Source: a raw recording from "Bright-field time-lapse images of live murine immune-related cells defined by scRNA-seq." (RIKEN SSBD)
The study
The depositors filmed single live mouse cells, then isolated each with an automated cell picker and assigned its type by single-cell RNA sequencing. One set covers three cell lines (T cell, leukemia, hematopoietic progenitor); another covers primary blood CD4+ T, CD8+ T and B cells.

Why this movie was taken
It is one of many recordings linking a cell's appearance over time to its sequenced type, and was not chosen for a particular event. This cell was assigned to the leukemia line; the three lines were apparently imaged as a mixture (inferred from the file name). Greyscale bright field, Nikon Ti2-E inverted microscope, 20x objective, one focal plane, no fluorescent marker; brightness is optical contrast and depends on focus. 30 frames, 1 min apart, 0 to 29 min. The single panel is a 32 x 32 µm crop, enlarged 4x to 0.08 µm per pixel, so fine detail is limited. The crop appears re-centred on the cell, so travel cannot be measured. No treatment, stimulus or control is recorded; medium, temperature and substrate are unknown.

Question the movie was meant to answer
What do the shape, outline and internal texture of this cell look like over 29 min, and do they change?

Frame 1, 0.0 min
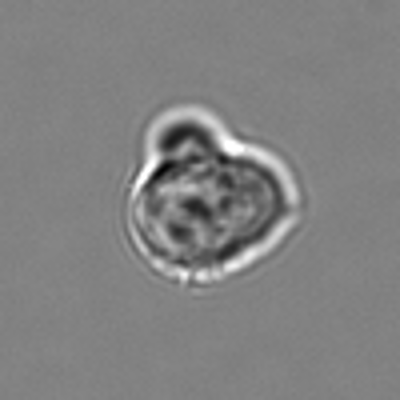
The subject is a single mouse leukemia cell, a blood-lineage cell that probably grows in suspension. Cells of this kind usually have a large nucleus in a thin layer of cytoplasm. Their shape is set by the actomyosin cortex, a contractile actin mesh tethered to the plasma membrane, working against internal pressure. Where that cortex weakens or detaches, cytoplasm can push the membrane out as a rounded bleb; actin polymerisation can instead drive a protrusion. Migrating leukocytes also keep a standing asymmetry, with an actin-rich lamellipodium at the front and a uropod at the rear (PMC2808253). Nothing is added to the cell here, so the movie tests how much its shape and texture change by themselves before sequencing gives it an identity.

At the start the cell is already asymmetric. Its body is about 13 µm across, and a smooth, dome-shaped protrusion about 5 µm wide bulges from one side above a constricted base. The dome lacks the mottling of the body, which suggests a bleb, a lobopod or a uropod that holds few organelles. The body also tapers to a blunt corner, and a tiny projection lies on a thin, beaded margin opposite the dome, possibly a membrane process. The dark patches inside could be nucleoli, chromatin or organelles; without a stain they cannot be told apart. The continuous outline suggests an intact cell. One frame cannot show whether the dome is growing or retracting, or whether it reflects motility, stress or early apoptosis.

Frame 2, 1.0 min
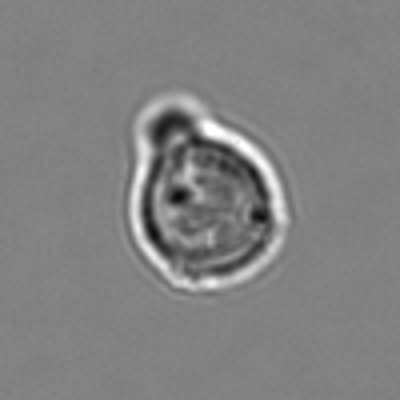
The cell remodels its whole outline within a minute, so its cortex is mechanically active or the cell has turned, or both. The body goes from a flattened oval, about 13 by 10 µm, to a nearly round profile about 12.5 µm across, and the blunt corner softens. More even cortical tension would round the body this way, although a loosely attached cell rolling could also show a rounder side.

The dome persists but is slightly narrower. One flank now runs smoothly into the body, while the other keeps its notch. That fits a bleb whose neck is widening as the body reshapes around it, or a lobopod; blebs in other cells often last a minute or two, so its survival does not decide between them. The tiny opposite projection is no longer distinct.

Inside, the broad dark patches have given way to two compact spots, one near the edge. These may be granules or vesicles brought into focus by cytoplasmic movement or rotation, so they are not evidence of chromatin condensation.

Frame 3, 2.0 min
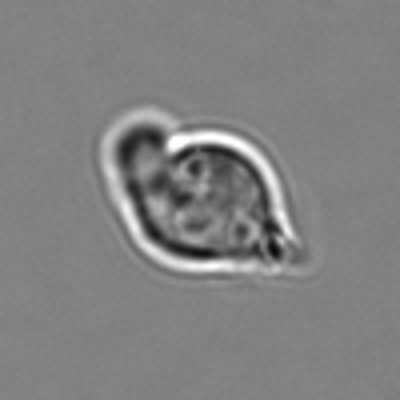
The cell now has two distinct ends, a broad lobe and a tapered point, with a total length of about 19 µm, and the point is probably its front. The rounding at 1 min was therefore transient. Against the faint background texture, the lobe's tip stays almost where it was while the pointed end reaches about 5 µm further, so the cell is extending away from the lobe, not flowing out through it. The axis also turns, with the lobe swinging about 25 degrees round the body.

In migrating leukocytes an actin-rich lamellipodium leads and a uropod trails (PMC2808253). On that pattern the dark granules or membrane folds crowded into the point would be ruffles at the leading edge, and the lobe would be the uropod. Its base has opened along one flank, leaving a sharp notch on the other, and mottled material now lies near the base, so it is continuous with the body and less like a sealed bleb. A tail held by an adhesion is less likely, because the pointed end itself moves outward. This single-axis shape weakens the apoptosis reading, since apoptotic cells usually bleb at many sites, but one extension does not prove sustained migration.

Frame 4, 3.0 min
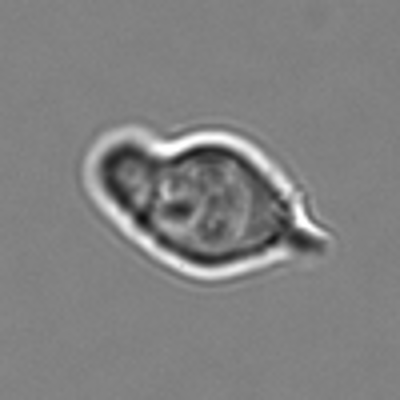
The cell strengthens the front-to-back axis it set up a minute ago, so the polarity has lasted and is less likely to be a chance view of a rolling cell. The body narrows and the lobe's sharp notch opens into a shallow waist. Texture now reaches well into the lobe, weakening the idea of an isolated, organelle-free bleb.

The pointed end has drawn out into a distinct stalk, roughly 3 µm long, with a concave flank at its base. Against the background its tip reaches about 2 µm further out while the lobe hardly moves, and the cell's centre has shifted about 5 µm toward the stalk since the start. The stalk is therefore probably an advancing process, not a rear being squeezed or a tail held by an adhesion while the body pulls away. The lobe, at the end that stays behind, would be the uropod.

Inside, a thin curved boundary now separates mottled contents from a smoother zone before the stalk. It is probably part of the nuclear envelope, which would place the nucleus mid-cell with clear cytoplasm ahead of it, as expected behind a leading edge, but focus or a turn of the cell could also have revealed it.

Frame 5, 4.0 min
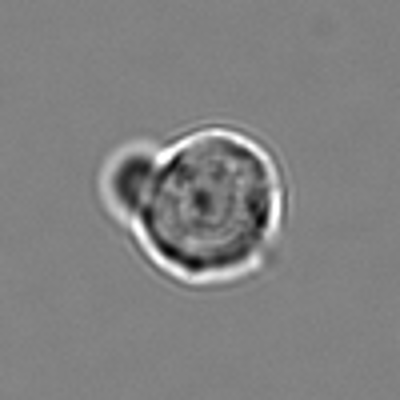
The cell gives up its elongated shape within a minute, rounding to a body about 12 µm across with the dome still attached. The stalk is gone from view, leaving only a break in the outline and a faint blur where it stood, with dark material just inside. That edge draws back by 3 to 4 µm relative to the background while the dome's outer edge moves less than 1 µm, so the cell has probably withdrawn a leading process that failed to carry the body with it. Tipping of the stalk out of the focal plane could contribute.

The dome is pinched at both flanks again and has lost most of its mottling, so cytoplasm may have drained back into the body as the neck tightened, or the dome may have lifted out of focus. The axis itself survives: the dome stays on the same side as at 3 min and the break marks the opposite end. The cell has shortened along its polarity without losing it. Having rounded at 1 min as well, it may be alternating between extension and withdrawal of its front.

Curved lines now ring much of the interior, probably partly the nuclear edge, around a dark spot that could be a nucleolus.

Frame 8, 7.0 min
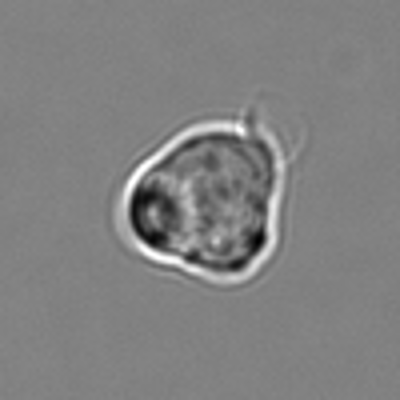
The cell keeps its two-ended axis and reworks the end opposite the dome into a thin, ruffled margin, so activity continues at the former stalk end. There the edge turns thin and beaded with a pointed tip at 5 min, then irregular and notched at 6 min, with a faint veil beyond it. This is probably an actin-driven lamella with ruffles, the usual behaviour of a leukocyte's front, though a cluster of small blebs is possible. By 7 min the cell has mostly withdrawn it, keeping a short process and faint arcs that may be thin membrane. Such rapid recovery of a smooth outline argues against apoptotic break-up. No clear net travel accompanies this ruffling.

The dome drops out of profile over the same time. By 5 min its neck has widened on one flank; at 6 min it is a blurred cap, and by 7 min its place is a blunt corner of a three-lobed body about 13 µm across. A ring-like feature about 4 µm wide, close to the dome's width, now lies inside that corner, so the dome has probably tipped over or under the body; merging through its widening base is the alternative. Having stayed on one side for at least six minutes, it behaves more like a lasting lobopod or uropod than a short-lived bleb.

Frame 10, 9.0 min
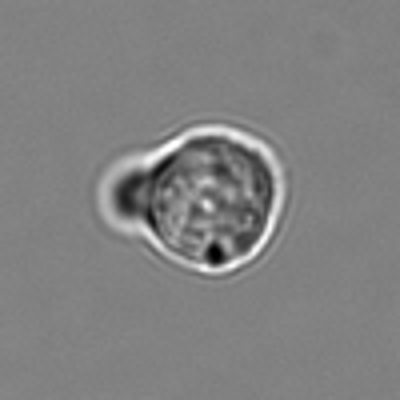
The cell draws in its lobed corners, and its dome comes back into profile on the same side as before, by renewed outgrowth or by tipping back into view. At 8 min the body is rounded and the dome is a blunt, blurred tip; by 9 min it stands about 4 µm out from a body 11 to 12 µm across. The ruffling at the opposite end was brief: the process there is gone by 8 min, and the last beading of that edge smooths out by 9 min. With its front withdrawn, the cell makes no clear headway.

Return to one site suggests a standing specialised region, such as a uropod, or a persistently weak patch of cortex. The dome stays out of focus compared with the body, which suggests it sits above or below the focal plane; it may therefore have tilted without being reabsorbed, with the ring at 7 min being its overlap with the body.

A curved boundary across the dome's base could be the nuclear edge, or cortex left behind as membrane detached, which would favour a bleb. The compact dark spot now beside the membrane is probably a granule or vesicle.

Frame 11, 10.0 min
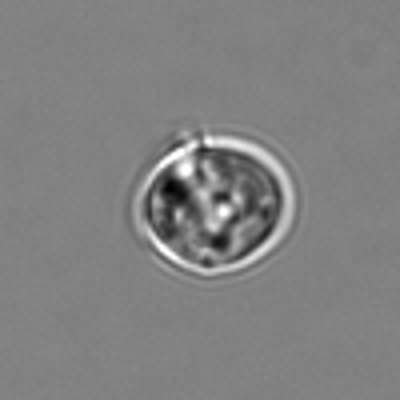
The cell loses its dome from view within a minute and becomes a smooth oval, about 12 by 11 µm, the most compact outline so far. Cortical contraction at the neck could have driven the dome's cytoplasm back into the body. However, the oval looks no larger in area than the 9 min body alone, so the dome has more likely swung above or below it. The soft, blurred edge left at the dome's former site, with a new dark patch just inside, fits either a last remnant or overlap.

A small notch with faint material outside it now interrupts the outline about a quarter turn from the old dome. It is probably a membrane fold or thin process, and resembles the break left at 4 min when the stalk was withdrawn, but it is not at the same place.

The interior turns from fine mottling to coarse light and dark patches, and the compact spot at the membrane fades. Organelle movement, rotation or a changed focal level could explain this; it is not evidence of chromatin condensation.

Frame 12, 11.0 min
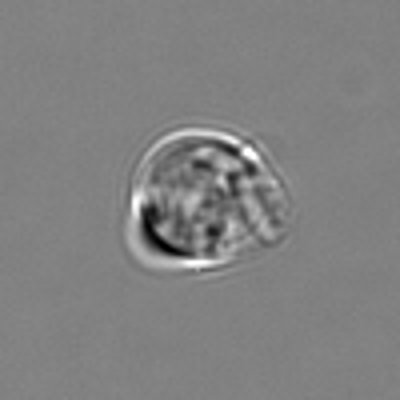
The cell breaks its compact oval within a minute, becoming active again at two separate sites. On the side away from the old dome, the strong edge contrast gives way to a faint, tapering lobe with streaks running roughly parallel to its margin. Low edge contrast suggests thin cytoplasm, so this is probably an actin-driven lamella with folds or ruffles, though an edge tilted out of focus could look similar. It recalls the thin, beaded edge seen on this side at 5 to 6 min, so the cell keeps choosing the end away from its dome for this kind of edge.

On the dome's side, about 40 degrees round from where it last stood, the cell bulges into a smooth corner, where a dark crescent separates the body from a featureless rim about 2 µm wide. This could be a low bleb, with the crescent marking the body's edge, or the dome partly hidden above or beneath the body.

The notch is no longer visible, and the coarse patches have returned to finer mottling. Such quick reversal supports movement or focus as their cause, not chromatin condensation.

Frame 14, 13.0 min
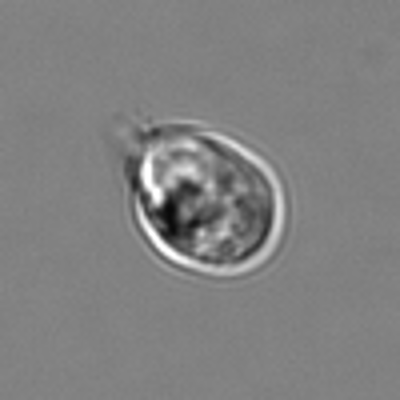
The cell moves its irregular, protrusive edge around its margin while its dome side stays put, then compacts into an oval about 14 by 11 µm with that activity confined to one end. At 12 min the thin lobe of 11 min has given way to a nearly round body with a folded, uneven margin over much of one side, plus a short pointed process near the lobe's former place. The bulge at the dome's side has left the outline, but a dark mass about 5 µm wide, close to the dome's width, lies just inside that margin. By 13 min most of the outline is smooth, and wispy material extends about 3 µm from a different end.

A travelling region of actin-driven ruffling would produce this. The active edge shifts by more than 90 degrees in two minutes, while the dark mass stays on one side within about 40 degrees, so turning of the whole cell in the plane cannot explain it alone. The wisps may be ruffles, or membrane fibres left by a withdrawn edge. The cell makes no clear net travel, as expected if its front keeps changing direction.

The strong light and dark patches are probably the dome overlapping the body, overlapping membrane or crowded organelles, and the smoothness elsewhere suggests the cortex still controls shape.

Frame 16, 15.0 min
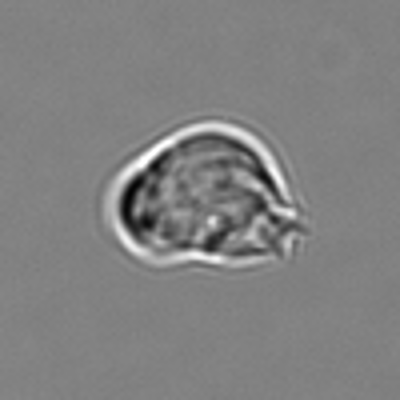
The cell probably tips up on end and back down, hiding and then showing its long axis, without swapping its ends. At 13 min wispy material marks one end. By 14 min the profile is a nearly round disc about 11 µm across, enclosing a dark ring about 5 µm wide, close to the dome's width. By 15 min the cell is about 16 µm long, with a smooth lobe at one end and a frayed tuft at the other.

The ring at 14 min and the lobe at 15 min lie on the same side as the dome did at 9 min, so this is not end-over-end tumbling. An end-on view, with the dome above or below focus, explains the small disc and ring better than contraction alone: the profile is the smallest so far and regains more than a third of its area in one minute. Rapid protrusion remains possible, because the tuft end reaches about 6 µm further out while the lobe end moves only about 2 µm.

The lobe and tuft recall the axis at 3 min, when the end away from the lobe extended, so the tuft is probably a ruffled front or retraction fibres, and the lobe the uropod. The 14 min dark ring and spots give way to fine mottling, so they do not show lasting chromatin condensation.

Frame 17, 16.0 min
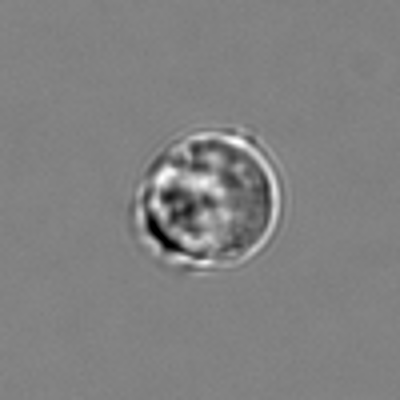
The cell has probably tipped onto its end again, hiding its long axis from the focal plane. Within a minute the 16 µm profile becomes a nearly circular disc about 11.5 µm across, close to the cell's width at 15 min, and both lobe and tuft leave the outline. That match, and the return of the small 14 min profile after one elongated frame, support tipping; withdrawal of the tuft end and rounding by cortical contraction remain possible, because depth is not recorded. The tuft side draws back about 4 µm while the lobe side hardly moves, so the lobe end stays in place.

The interior is now lopsided. A cluster of dark spots about 5 µm wide, ringed by bright patches, lies toward the side where the lobe was, while the opposite side stays finely textured. The cluster may be the lobe seen through the body, or organelles gathered beside the nucleus. A dark crescent and doubled margin beside it suggest overlapping membrane or a low bleb. The outline remains closed, and earlier patchiness reversed within a minute, so this does not show chromatin condensation.

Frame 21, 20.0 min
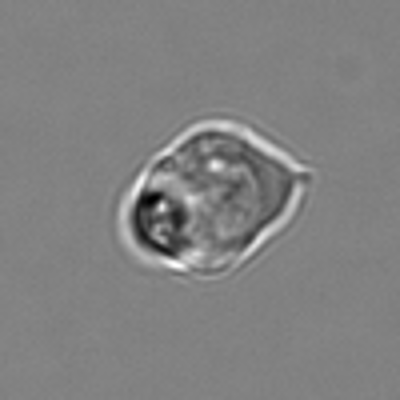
The cell moves its protrusive activity from one side to the other and draws itself out again, while its dark cluster stays on the side the dome has held. At 17 min it is still a near-disc. At 18 min thin processes stick out beside the cluster, but by 19 min they are gone and a tuft and folded membrane veil occupy the opposite side. By 20 min that side is a smooth taper ending in a fine point, and the cell is about 16 µm long.

Rigid rotation should carry cluster and processes together, so the switch of processes favours local actin-driven ruffling and retraction, with some tilting still likely.

The cluster, 4 to 5 µm across, matches the dome in width, and at 20 min it lies inside a rounded end whose soft, broad rim resembles the out-of-focus dome. It is therefore probably the dome seen obliquely against the body, although crowded granules, vacuoles or organelles could add to it. A curved boundary, probably the nuclear edge, separates mottled contents from clear cytoplasm in the taper, the same arrangement as at 3 min, so the point is probably the front. The cell's net travel since 9 min is only about 2 µm, so this front has not yet carried it anywhere.

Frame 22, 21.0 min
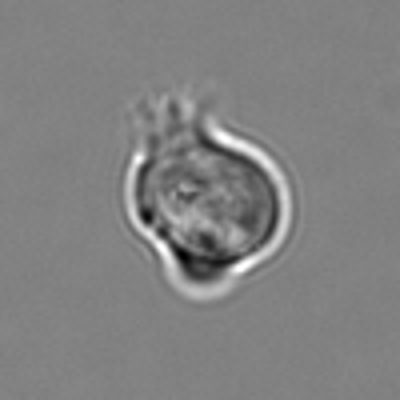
The cell swings its axis round and starts to move, returning to the two-ended form seen at 15 min. A smooth dome about 5 µm wide bulges about 3 µm from one end, and a tuft of several fine processes, 4 to 5 µm long, fans from the roughly opposite end. The dome lies some 60 to 80 degrees round from where the dark cluster was, and the tuft about 100 degrees round from the 20 min point, so much of the cell has probably turned, with a new front forming as the old point withdrew; that flank is now a smooth, rounded edge.

The cell's centre shifts almost 5 µm against the background, roughly toward the tuft, its largest step so far. The tuft is therefore probably the actin-rich leading edge, ruffled or spread into fine processes, and the dome the uropod, as in other polarised leukocytes (PMC2808253). One step could still be partly shape change.

The dark cluster has gone, leaving a few spots along the membrane near the dome. Because it matched the dome in width and vanished as the dome came into profile, it was probably the dome overlapping the body. A curved boundary closes off the mottled, probably nucleus-rich body from the dome, whose interior is mostly plain.

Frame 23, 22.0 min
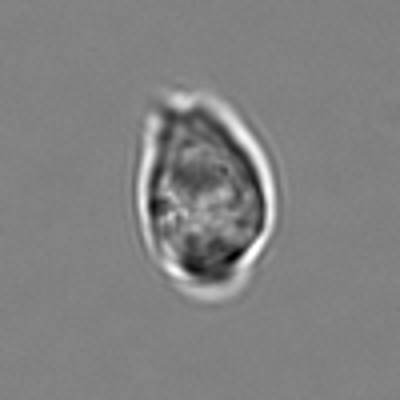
The cell keeps the two-ended axis of 21 min but stretches along it, its body narrowing from about 13 to 11 µm and drawing into a pear shape about 16 µm long. Both ends keep their bearings and a dark spot persists on the same flank, so tumbling is unlikely here. Cortical contraction along the flanks probably squeezes the cell lengthwise, although a roll about the long axis could also show a narrower side.

At the tuft end, the fine processes give way to a smooth-sided taper with a blunt, notched tip. The cell has probably gathered or withdrawn them while cytoplasm moved into that end, though some may lie out of focus.

The dome flattens into a shallow cap as its waist opens. The curved boundary at its base is no longer distinct, and dark material reaches the cap, so body and dome now look continuous, as in the lobe's open phase at 2 to 3 min. Both ends shift by 1 to 1.5 µm in the direction of the taper, so the cell appears to be creeping that way with the dome behind, though a step this small is near the limit of what can be read.

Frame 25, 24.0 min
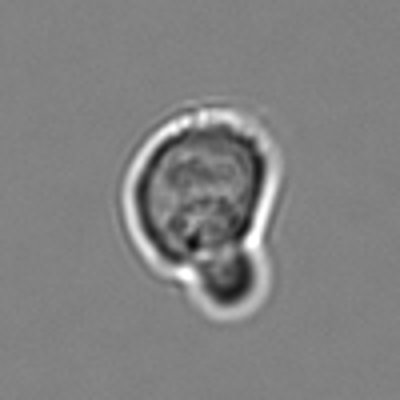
The cell advances away from its dome, which is drawn out behind it and then pinched at the neck. By 23 min the dome is a broad lobe with sloping shoulders, while the opposite taper has rounded off, leaving only a faint veil and a fine process about 3 µm long. By 24 min the body is a rounded 12 to 13 µm profile, the dome stands about 5 µm out with a sharp notch on each flank, and the veil has given way to a beaded edge, probably membrane gathered into small folds or ruffles.

Against the background, the dome's tip advances by less than 1 µm while the cell's centre moves about 2.5 µm away from it, obliquely toward the ruffled side. The dome therefore lengthens because the body leaves it behind, not because cytoplasm pushes it outward, as expected of a uropod at the rear. The 22 min flattening was brief, not lasting absorption of the dome into the body.

A local cortical band may be squeezing the neck. Granular material stays in the body beside it while the dome remains plain. The axis has now lasted since 21 min, which argues against tumbling here and suggests genuine polarity, with the dome trailing.

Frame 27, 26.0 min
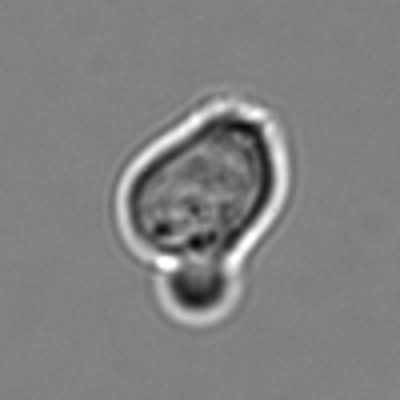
The cell pushes out a leading lobe and then moves bodily into it, its clearest step of migration so far. At 25 min a blurred, low-contrast lobe stands about 3 µm out at the end opposite the dome, while the dome shortens from about 5 to 3.5 µm. By 26 min the lobe has become a smooth, blunt taper filled by the body, and the cell's centre has moved about 6 µm against the background, in the direction in which the lobe pointed. The dome's tip is carried about 5.5 µm the same way, so this is travel and not a mere change of shape. The lobe is therefore probably a pseudopod or lamella at the front, blurred because it is thin or out of focus, and actin growth there with contraction behind could drive the step.

The dome is again about 4.5 µm long, pinched at both flanks and trailing, which supports a uropod over a bleb or a leading lobopod.

Dark spots gather at the dome's neck and stay there in all three frames while the dome remains plain. Because the dome is seen in profile, they cannot be its overlap; they are probably granules, vesicles or other organelles behind the nucleus. In migrating lymphoblasts the microtubule-organising region gathers at the base of the uropod (PMC2794375).

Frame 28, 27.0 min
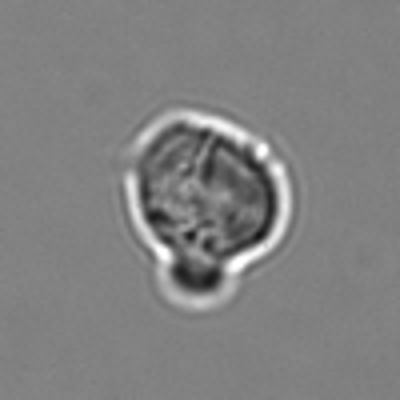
The cell shortens while keeping its axis, because its rear catches up with its front. Against the background the dome's tip moves forward about 4 µm, the front edge advances only about 1 µm, and the cell's centre gains about 3 µm. Contraction of the rear cortex, which follows extension in amoeboid migration, probably drives this. The blunt taper rounds into a body about 12 to 13 µm across, and the dome shrinks from about 4.5 to 3.5 µm while its neck stays pinched. The cell may also have thickened in depth or tilted; one focal plane cannot separate these.

As the taper rounds up, a narrow crease about 4 µm long appears, running inward from that margin, with a small bead on the edge nearby. This is probably slack membrane folding, although a cleft in the nucleus brought into focus could look similar. A break in edge contrast on one flank suggests a thin or out-of-focus margin, not rupture.

Dark spots remain at the neck for a fourth frame while the dome stays plain, strengthening the idea of organelles or granules held behind the body.

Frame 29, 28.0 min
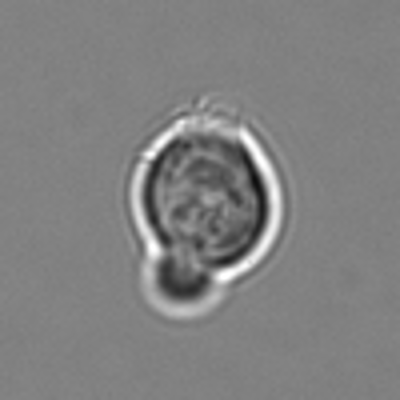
The cell resumes activity at its front, the end opposite the dome, where the smooth margin gives way to a flat, low-contrast edge about 5 µm wide, with fine wisps reaching about 2 µm beyond it. That edge reaches about 2 µm further out while the dome's tip moves less than 1 µm, so extension leads again after the rear's catch-up at 27 min. The wisps are probably actin-driven ruffles or membrane fibres, resembling the tufts seen at this end before. The crease there vanishes as they appear, which fits slack membrane unfolding, though a nuclear cleft leaving focus is not excluded.

The body narrows from about 13 to 12 µm while the dome stays near 4 µm, so the shortening at 27 min did not continue. Mild contraction of the flanks could do this, but the dome also sits further to one side of its end, so some rotation is likely.

The broken flank margin is continuous again, supporting the view that it was not a rupture. Only one clear dark spot remains at the neck, with others deeper inside, so the granules proposed there are not firmly trapped. Curved lines now cross the body, probably partly the nuclear edge.

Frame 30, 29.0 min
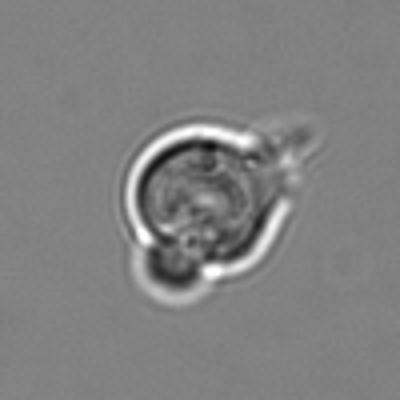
The cell stops advancing and turns its front aside while its dome stays put. The frayed margin opposite the dome has closed into a smooth, continuous outline, and a new gap in edge contrast, 5 to 6 µm wide, opens about 60 degrees round the body, with a blurred tuft reaching about 3 µm beyond it. The dome barely moves, and the pale central patch and nearby dark contents hold their places, so simple in-plane rotation cannot explain this. Local actin-driven ruffling with withdrawal of the old edge is likelier, though some tilting remains possible. The cell is probably steering by choosing a new leading site while its uropod holds still, and the two-ended axis kept since 21 min has bent.

A curved boundary, probably the nuclear edge, separates mottled contents from smoother cytoplasm tapering toward the tuft. Several dark spots again sit at the dome's neck, so the granule loss suggested at 28 min was temporary.

Over 29 min the cell reshapes repeatedly, with reversible texture changes and no visible break-up. Against the background it ends about 21 µm from its start, about 16 µm of it between 20 and 28 min with the dome trailing, so it probably migrated; a drift of the stage is not strictly excluded.

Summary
This leukemia cell probably behaves as a polarised, amoeboid leukocyte: an actin-rich edge ruffles and extends at one end, while a knob-like dome, probably a uropod, marks the rear. With no recorded stimulus, its outline changed from minute to minute. It began with a plain dome about 5 µm wide (0 min), extended a process from the opposite end while the dome stayed put (2 to 3 min), then withdrew it and rounded up (4 min). A thin ruffled margin came and went opposite the dome (5 to 7 min); the dome left the profile by 7 min, returned at 9 min and was lost from view at 10 min. From 11 to 20 min, frayed margins appeared at several sites and near-discs (14, 16 to 17 min) alternated with forms about 16 µm long (15, 20 min). A dark mass of the dome's width stayed mostly on the dome's side, so the cell was probably tipped on end, and it made little net travel. At 21 min the axis swung round, and by 28 min the cell had moved about 16 µm with the dome trailing, including about 6 µm in one minute into a lobe put out at 25 min. At 29 min it stalled and its front moved sideways.

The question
The movie largely answers the question. The shape and outline clearly change: domed oval (0 min), two-ended with a pointed process (3 min), three-lobed (7 min), compact oval (10 min), tufted (15 min), pear-shaped (22 min), and round with dome and tuft (29 min). Profile area also changes, from about 150 µm² (3 min) to 90 µm² (14, 16 min) and 160 µm² (26 min), so depth or tilt must change too. The edge is mostly smooth, with local thin, beaded or frayed stretches. The inside is mottled, with dark spots and curved lines that are probably partly nuclear edge, while the dome is usually plainer. Texture also changes, for example from 10 to 11 min, but reversibly. One focal plane cannot fully separate remodelling from tilting, and unstained structures remain unidentified. One cell cannot show whether this appearance typifies the line, but other recordings of the line include cells with a knob at one end and a ruffled edge at the other, and at least one cell that is mostly round later on.

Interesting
First, the cell travelled about 21 µm net, read from the faint background texture that shifts as the crop follows it; the same reading gave about 2 µm for a round T-line cell. I am fairly confident of the movement from 20 to 28 min, less so of smaller steps, and stage drift is not strictly excluded. Uncropped tracking with fixed beads would settle it.

Second, the dome recurs on a slowly shifting side and trails during travel, lasting far longer than a typical bleb, which retracts in 1 to 2 min (PMC4632591). It is probably a uropod. I am moderately confident. Labelled ezrin or CD44 with actin and membrane in 3D, and blebbistatin, would test this.

Third, dark spots gather at the dome's neck from 24 to 27 min and again at 29 min. They may be organelles collected behind the nucleus, since in migrating lymphoblasts the microtubule-organising region moves to the base of the uropod (PMC2794375). Confidence is low. Nuclear, centrosomal, lysosomal and mitochondrial dyes with fast z-stacks would distinguish these.

